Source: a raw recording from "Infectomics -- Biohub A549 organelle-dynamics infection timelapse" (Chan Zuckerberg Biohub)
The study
Live A549 human lung adenocarcinoma cells carrying a fluorescent organelle reporter are imaged in 3D over time on Mantis, a combined label-free and light-sheet microscope. With this marker, uninfected and dengue-infected (MOI 5) wells were filmed.

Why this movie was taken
It is one of 12 uninfected fields (wells B1 and B4; no virus or vehicle added), for comparison with infected wells. Top panel: fluorescence, green = TOMM20 (mitochondria), magenta = mCherry viral infection sensor. From general knowledge, not the record, such sensors sit in the endoplasmic reticulum and move into the nucleus once cut by the viral protease. Bottom panel: label-free phase of the same field, one plane. There are 50 frames, 28 min apart, from 4.5 to 27.37 h after the other wells were infected (taking the archive's time as the first frame); 0.189 µm per pixel. The fluorescence is a projection that may not span the whole cell depth, shown at gamma 0.7 with fixed contrast; bright parts can saturate. Bleaching, drift and focus are uncorrected. Straight-edged cut-offs in the fluorescence are unexplained in the record and should not be read as cell borders. Fields of one well may overlap.

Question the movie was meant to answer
Without virus, how do the mitochondria, the sensor signal and the cells look and behave over about 23 h?

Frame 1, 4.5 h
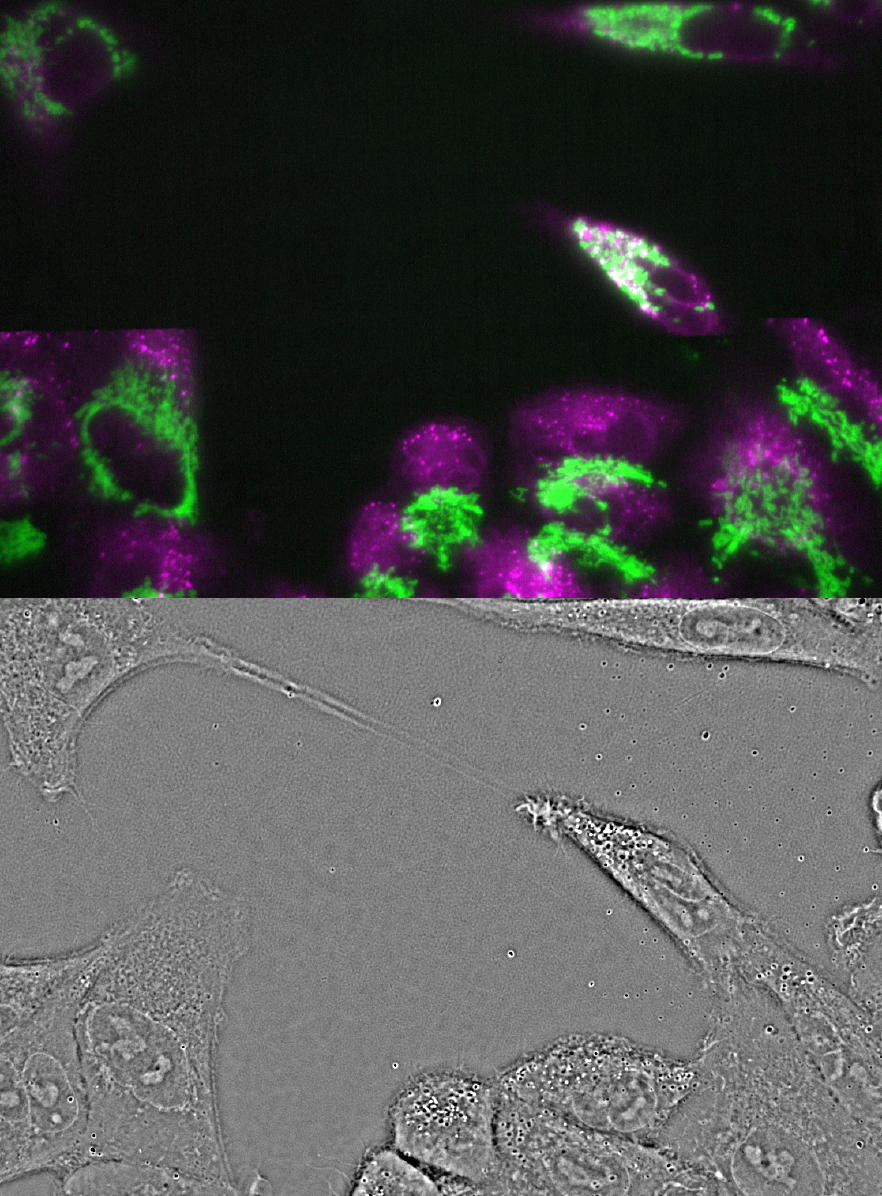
These A549 cells are epithelial-type lung carcinoma cells that spread, crawl and divide on the substrate. TOMM20, an outer-membrane receptor of the protein-import machinery, marks mitochondria, which normally move on microtubules and keep fusing and dividing. The mCherry sensor should stay outside the nucleus unless viral protease cuts it. With no virus added, the movie tests how much mitochondria, sensor and cell shape vary on their own.

The cells now look viable and well attached, in a sparse culture with open space to move into. Flat cells have smooth nuclear outlines and prominent nucleoli, and none is clearly in mitosis. Mitochondria gather around nuclei, as a mesh in the broad cell at lower left but as thick, rounded clumps in the spindle-shaped cell. That cell is also packed with granules and has a ruffled tip, to which a long, thin process runs from the cell at upper left. This could be a retraction fibre or a bridge left from division.

In the spindle cell the sensor leaves the nucleus relatively dark, consistent with uncut protein. Its bright puncta there and elsewhere are possibly mCherry accumulating in lysosomes. Among the lower cells the sensor sits offset from the phase outlines, probably channel misalignment, so its separation from mitochondria there is not evidence of organelle segregation.

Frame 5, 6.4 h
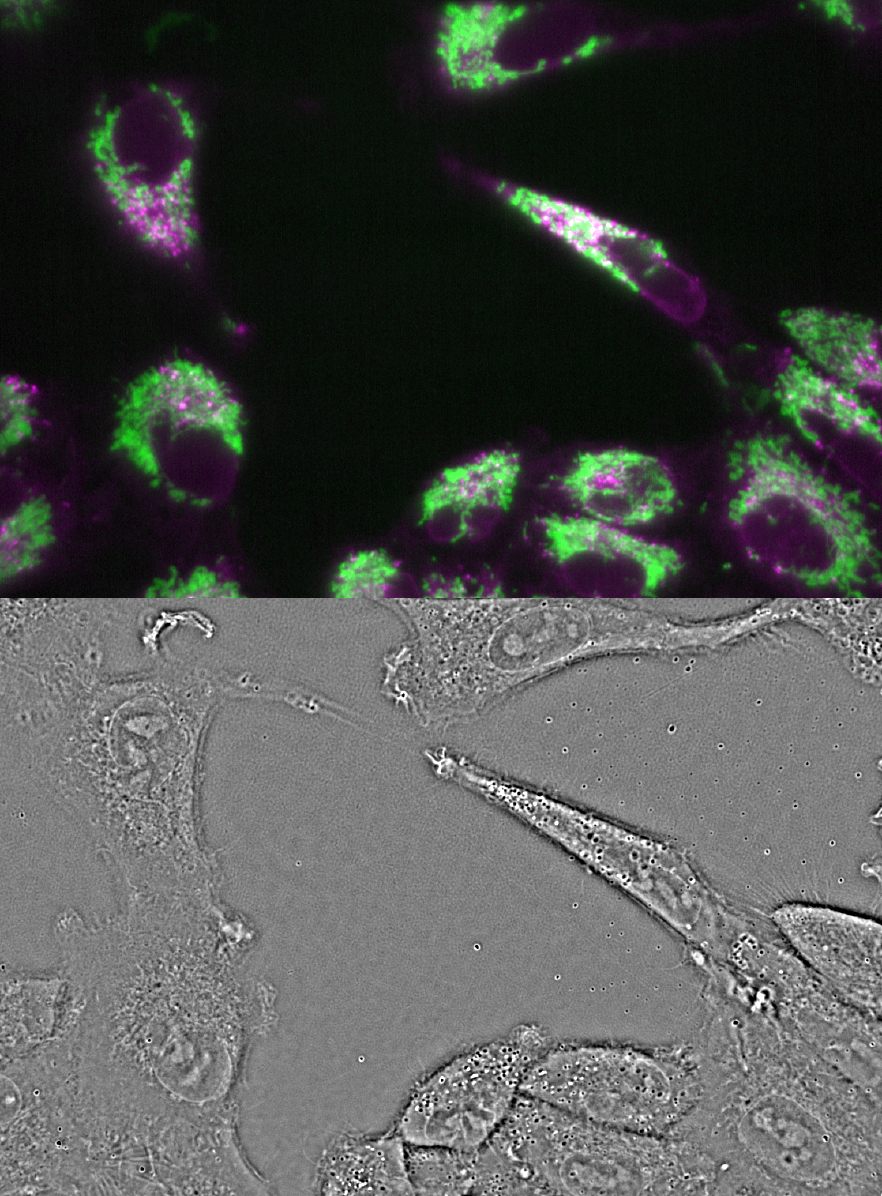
The cells are migrating into open space, each polarised with actin ruffles at one end. The upper cell has moved its nucleus about 30 µm leftward in under 2 h, behind a broad ruffled front and ahead of a narrowing tail. The upper-left cell ruffles downward until it meets the broad cell below. In both, mitochondria and sensor puncta lie mainly ahead of the nucleus, probably because microtubules and the centrosome face forward. The spindle cell stretches toward the upper-left cell, whose long process shortens and fades, which fits a retracting tail but does not exclude a division remnant.

At the right edge, a cell spreads in with filamentous mitochondria fanned along its protrusion, then pulls back, leaving hair-like retraction fibres. Its mitochondria compact as it does so, so their layout follows cell shape.

In the lower cells, sensor and TOMM20 now coincide, supporting the earlier misalignment reading. Nuclei remain dim in sensor, giving no sign of cleavage.

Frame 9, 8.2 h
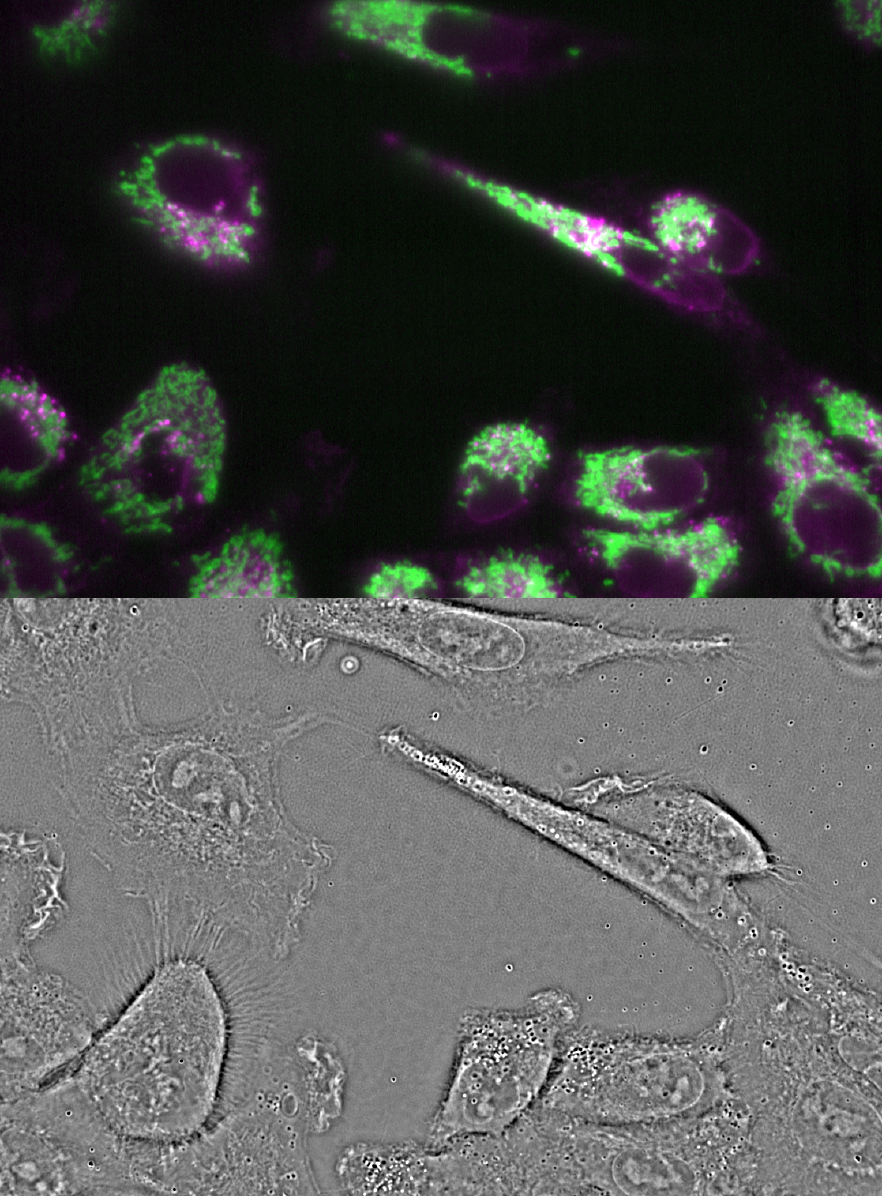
One cell is probably entering mitosis: within about 28 min the broad lower-left cell pulls in its margins and thickens, leaving a fringe of straight retraction fibres that mark its former footprint. Its smooth nuclear outline is no longer clear, and mitochondria spread around a smaller dark centre instead of lying on one side of the nucleus, as expected when the envelope breaks down and the cytoskeleton is rebuilt. Condensed chromosomes are not resolved, so simple retraction remains possible.

Another cell, probably the one that retracted at the right edge, returns rounded and blebbing, its nucleus intact and trailing. It reaches the spindle cell and switches to a ruffled lamella, suggesting that pressure-driven blebs gave way to actin-driven spreading. Sensor outlines its nucleus, consistent with ER and nuclear-envelope membrane and uncut protein.

The spindle cell thins further, drawing its mitochondria into a file along its extending process. The upper cell frees its tail from a neighbour and keeps migrating.

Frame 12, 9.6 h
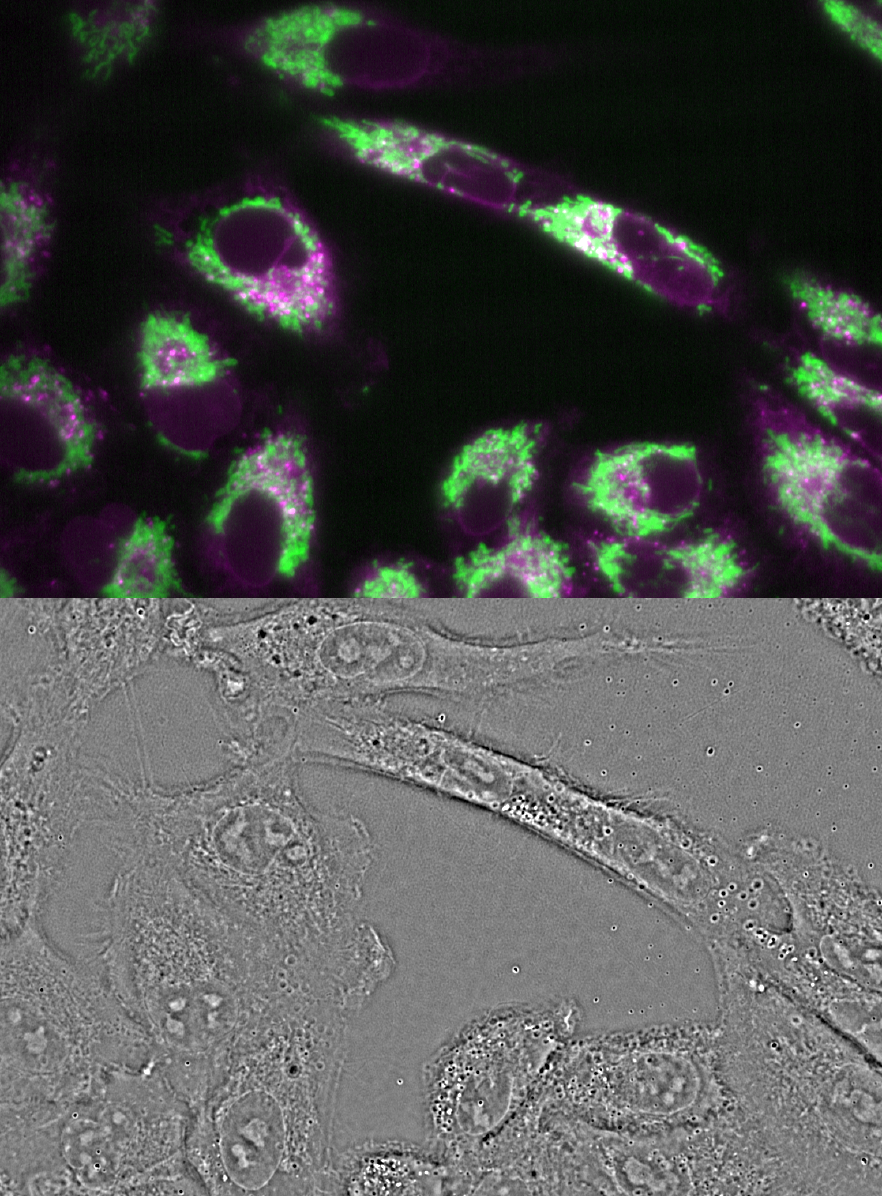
The cell that pulled in its margins has very probably divided. By 8.7 h, within 28 min, its footprint held two spreading cells with similarly dim mitochondria, joined by a bright bridge. That bridge then shrank to a small spot, as expected of a midbody, so simple retraction is now unlikely, although the furrow itself fell between frames. Both presumed daughters have rebuilt nuclei and regathered mitochondria to one side within about an hour.

Their nuclei carry a faint, diffuse sensor haze, but it is no stronger than in undivided neighbours: it matches the nucleus of the broad cell bordering the gap and lies only slightly above that of the cell just below. It stands out because the daughters' own cytoplasm is thin and dim. The haze therefore gives no sign of soluble mCherry trapped as the nuclei re-formed; out-of-focus cytoplasm above and below the nuclei could account for it.

The formerly blebbing cell crawls along the spindle cell, overtakes it and moves its nucleus nearly 50 µm in about 1.4 h, perhaps guided by its neighbour's edge. The spindle cell's nucleus barely moves, while its mitochondria withdraw from the long process and cluster ahead of the nucleus, again following cell shape.

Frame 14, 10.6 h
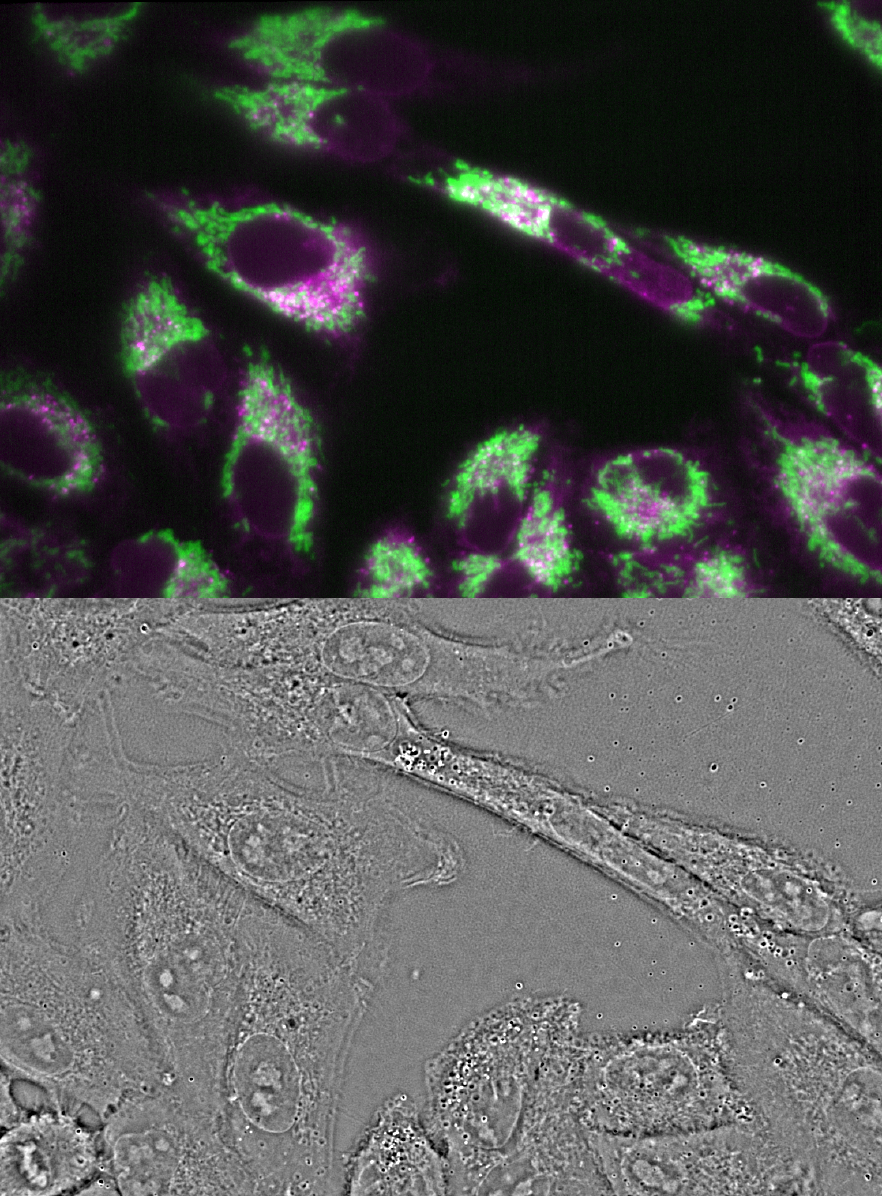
The cells along the upper edge of the gap now move as a chain. The formerly blebbing cell crawls about 20 µm further in an hour and squeezes in beside the upper cell, whose nucleus has stalled, possibly through contact inhibition. The spindle cell follows while its nucleus narrows, and a third cell slides up beside it from behind. All three keep mitochondria ahead of the nucleus; neighbouring cell edges probably guide them.

The broad cell bordering the gap shifts its ruffling to a new lobe facing open space. As it elongates, a fold-like, sensor-lined indentation in its nucleus smooths out, suggesting that stretching flattened the envelope.

At the lower-left corner, a cell becomes tightly rounded within 28 min, with scattered, dim mitochondria and a bright bar about 10 µm long across its middle in phase, which looks like a plate of condensed chromosomes. A hazy nucleus lay at the same place one frame earlier, so mitotic rounding of a resident cell is much likelier than detachment or entry from outside.

The presumed daughters, the leading cell and the broad cell all carry a similar faint nuclear haze, so it still does not single out recent division.

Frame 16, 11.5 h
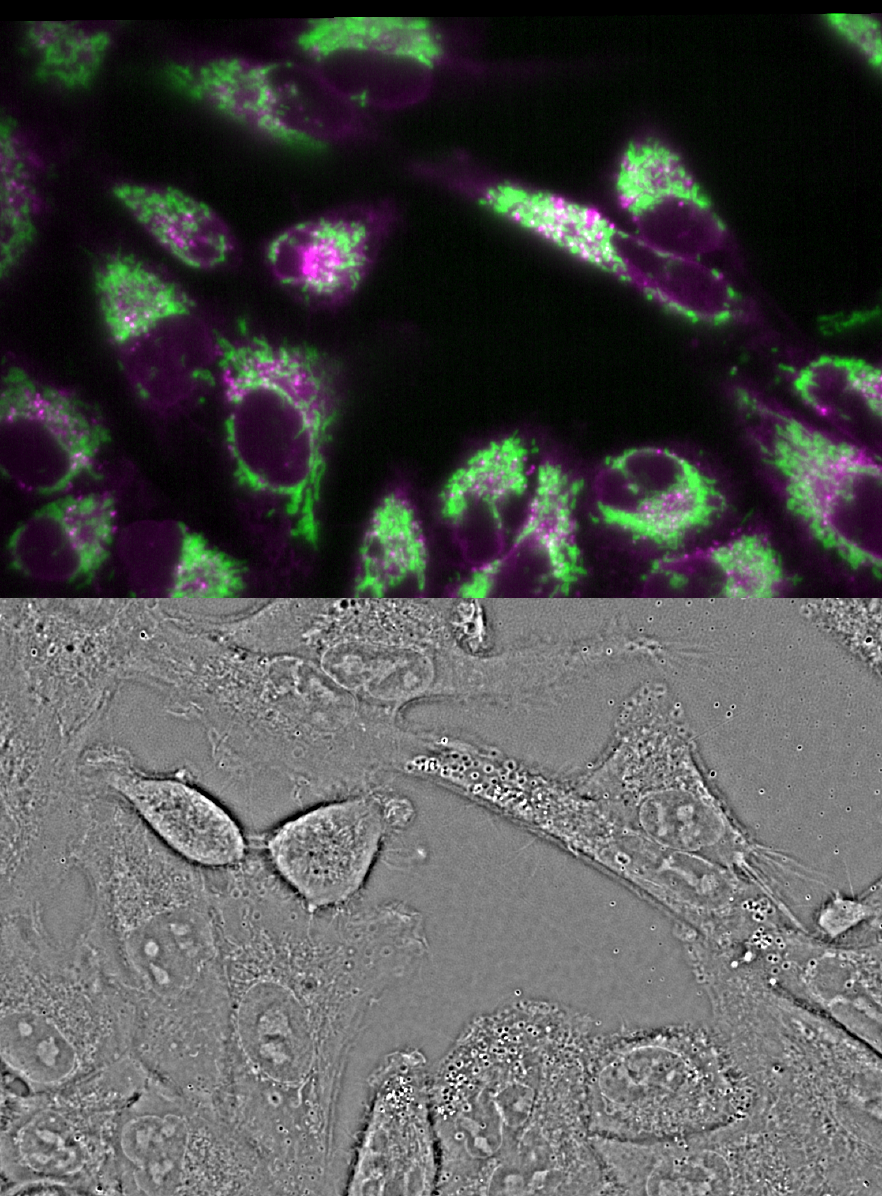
The broad cell bordering the gap divides. It first pulled into a thick, round body tethered by retraction fibres and one long process. Within another 28 min it had become two bright-edged, still thick cells joined by a narrow intercellular bridge. Mitochondria pass to both daughters and lie mostly away from the bridge, the right daughter holding about 1.2 times as much TOMM20 signal, but it holds at least twice as much of the compact, bright sensor signal. If that signal is lysosomal, the organelles were probably clustered and not partitioned evenly. The nuclear smoothing I ascribed to stretching may instead have been preparation for mitosis.

The lower neighbour ruffles into the vacated space. The third chain cell turns off the spindle cell's edge, ruffles into open space and moves its nucleus about 25 µm; mitochondria fill the new front while fibres trail behind, so neighbour guidance can be overridden.

The lower-left rounded cell has flattened, with a clear nucleus and regathered mitochondria, which favours completed mitosis over death, although no sister is identifiable.

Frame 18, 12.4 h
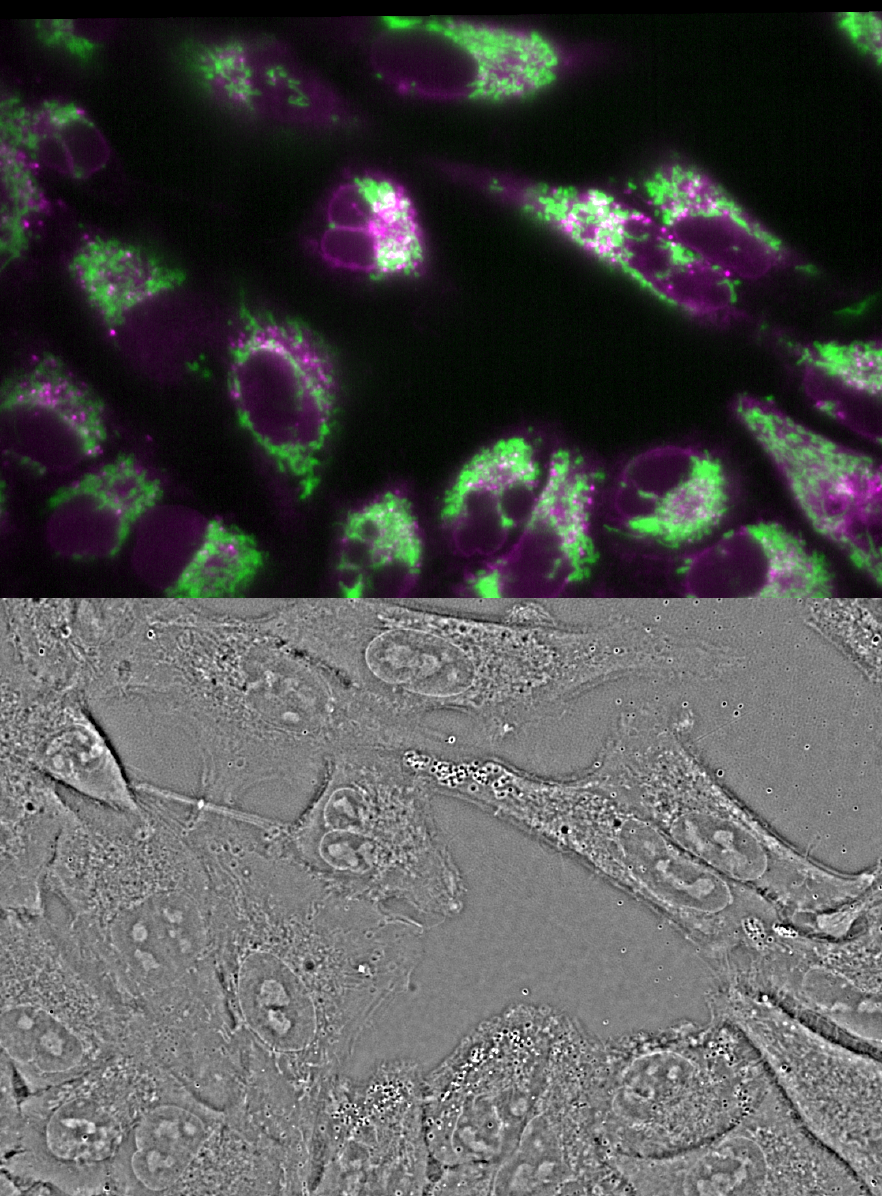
The daughters of the latest division are flattening, rebuilding nuclei and moving apart while still joined, so abscission is not complete. Their bridge has stretched from about 19 µm at 12.0 h into a thread about 30 µm long with a bright swelling, probably the midbody. The right daughter spreads faster, pushing a ruffled front away from its sister; its mitochondria and sensor puncta now lie on that side, with the nucleus nearer the bridge. Its puncta have loosened from one bright cluster, so they probably re-spread with the interphase microtubules.

Sensor-lined membrane divides the right daughter's nucleus into two compartments, each with nucleolus-like material. The left daughter shows a similar partition, and the mother had a fold, so lobed nuclei seem likelier than failed cytokinesis, though separate nuclei remain possible. Their interiors stay dimmer than the rims, as expected of uncut sensor in the ER and nuclear envelope.

The upper cell reverses: mitochondria move to the right of its nucleus, which shifts about 7 µm that way. The third chain cell's nucleus also moves back from its new front, beside the spindle cell, so polarity is readily reset.

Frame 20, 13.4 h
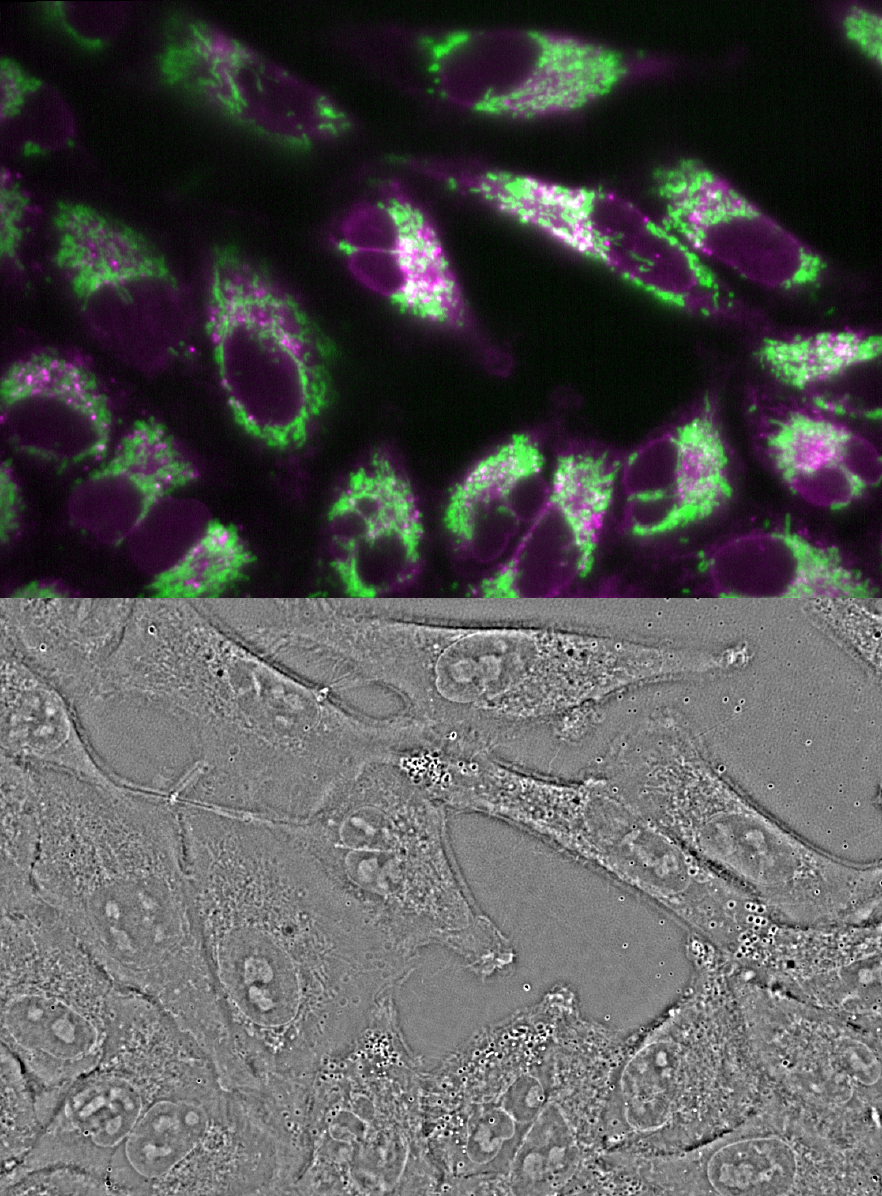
A long cell at the right edge very probably divides. It had already narrowed and lost its clear nuclear outline at 12.4 h. By 12.9 h it has become two rounded bodies lying end to end along its former long axis, the larger one blebbing and the smaller partly outside the field, both with mitochondria and sensor puncta mixed throughout. By the next frame the visible daughter is flat, with a sensor-rimmed, lobed or two-part nucleus and regathered mitochondria, and a bright midbody-like spot lies between it and the place its sister occupied. The furrow fell between frames and the sister then leaves view, so transient contraction is unlikely but not fully excluded. A lower-left neighbour elongates into the vacated space.

The right daughter of the 11.5 h division narrows its broad front into a process with a ruffled tip. Sensor reaches that tip while mitochondria stay behind, so ER or cytosolic signal probably extends beyond the mitochondrial network. The bridge to its sister persists nearly 2 h after furrowing, stretched to almost 50 µm, as both flatten. TOMM20 now lies within the cleft between the nuclear compartments, so cytoplasm enters it, making separate nuclei more plausible than I allowed.

The upper cell's reversal is sustained: its nucleus advances about 10 µm while its fan tapers to a ruffled tip. The third chain cell separates from the spindle cell.

